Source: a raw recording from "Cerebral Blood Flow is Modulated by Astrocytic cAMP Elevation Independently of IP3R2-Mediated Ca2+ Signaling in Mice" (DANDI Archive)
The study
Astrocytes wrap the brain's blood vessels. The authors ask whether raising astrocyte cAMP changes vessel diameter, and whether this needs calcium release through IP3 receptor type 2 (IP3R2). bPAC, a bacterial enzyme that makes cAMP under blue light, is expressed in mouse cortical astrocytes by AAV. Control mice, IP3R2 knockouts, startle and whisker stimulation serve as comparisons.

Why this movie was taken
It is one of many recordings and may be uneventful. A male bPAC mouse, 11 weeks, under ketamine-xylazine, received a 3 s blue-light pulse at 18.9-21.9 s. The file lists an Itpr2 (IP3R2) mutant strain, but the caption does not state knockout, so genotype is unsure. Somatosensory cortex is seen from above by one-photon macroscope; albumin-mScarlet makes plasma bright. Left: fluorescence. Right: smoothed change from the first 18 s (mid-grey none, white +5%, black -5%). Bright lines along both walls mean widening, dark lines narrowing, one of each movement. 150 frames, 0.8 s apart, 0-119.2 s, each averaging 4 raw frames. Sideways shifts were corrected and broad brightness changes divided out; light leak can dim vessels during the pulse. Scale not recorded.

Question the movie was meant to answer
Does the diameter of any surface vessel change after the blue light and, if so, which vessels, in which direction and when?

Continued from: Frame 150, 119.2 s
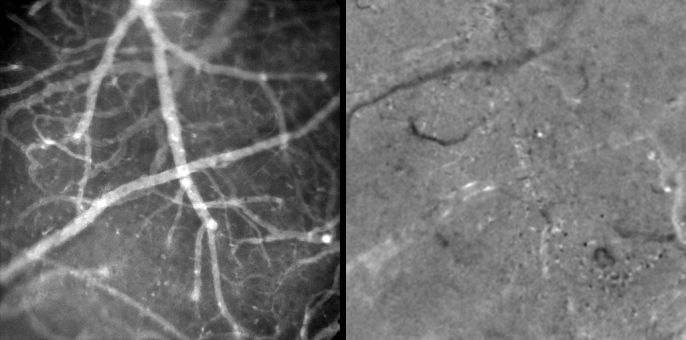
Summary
Pial arteries supply this cortex and venules drain it. Arterial smooth muscle sets calibre, and astrocytes can influence its tone through their endfeet. Before the light, the long crossing vessel, probably an artery, showed short patches of paired wall brightening, consistent with vasomotion, and its mean width had crept up by about 0.5%. During the pulse (18.9-21.9 s), the arteries dimmed across their whole width and recovered by 22.4 s, probably because of light leak. The crossing artery was about 2% wider by 28-31 s, then widened steeply from 32 s to about 6% by 38 s and nearly 8% at 48 s. It was still about 6% wider at 64 s, fell to about 3% by 69 s, wavered at 3-4% until 85 s and was under 1% by 90 s. A thin vessel near the field's edge, probably another arteriole, widened by about 10% over much the same period. Weaker, wandering patches of 1-2% followed to the end. The main branching tree kept its width to within about 1%. Throughout, before and after the light, venules carried alternating plasma-rich and probably red-cell-rich blood, seen as whole-lumen signals travelling downstream.

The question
The movie answers most of it. The long crossing artery clearly widens after the light, and a thin arteriole near the field's edge probably widens with it. The steep rise begins about 13 s after light onset, with a small, ambiguous start from 9 s; the peak comes about 29 s after onset and most of the widening has gone by 90 s. I saw no convincing narrowing, and no matching change in the main tree; venous changes fit blood composition, although small venous diameter changes could be hidden beneath them. Cause is unresolved in this trial. Other recordings favour a light-linked response: after a 1 s pulse in the same mouse the same artery widened by about 2% from a similar time, and in two other bPAC mice given 3 s of light arteries widened by about 2-4% from about 28-32 s. One control recording, with a shorter pulse and different vessels, showed no paired-wall widening. Against this, the same mouse's artery also narrowed by about 5% late in its 1 s recording, so slow drifts of similar size occur. Genotype is uncertain, so this cannot test IP3R2.

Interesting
1. One artery dilates while the branching tree it crosses does not. The tree's blood composition is steady, unlike the venules', which favours an artery, but it keeps its width in both recordings of this mouse, and a similarly sharp, bright vessel in another bPAC mouse also stayed fixed while arteries widened. It may be an unresponsive artery, a vein or a vessel of the overlying membranes, so the selectivity is not yet a difference between arteries. Flow direction, smooth-muscle labelling and expression mapping would settle it.

2. Venules that share an outlet often carry opposite plasma content and exchange it within seconds, sometimes as unmixed streams side by side. Uneven red-cell distribution among capillaries could produce this. I am fairly sure of the travelling slugs, less so of their composition. Labelled red cells imaged by fast two-photon microscopy would show it. The long faint vein's darkness is probably the same kind of signal: it began about 14 s, before the light, and in the same mouse's 1 s recording this vein brightened while the artery dilated, so I do not link it to the dilation.

3. A fine loop, probably a capillary, loses its plasma signal abruptly at about 73 s and stays dark to the end, while vessels joined to it clear within seconds. A stalled, red-cell-packed capillary would fit, as would a small focus change; most stalls reported elsewhere are shorter than 8 s [PMC10495839]. Confidence is moderate that the change is real and low on its cause. Labelled red cells followed through this loop would test it.

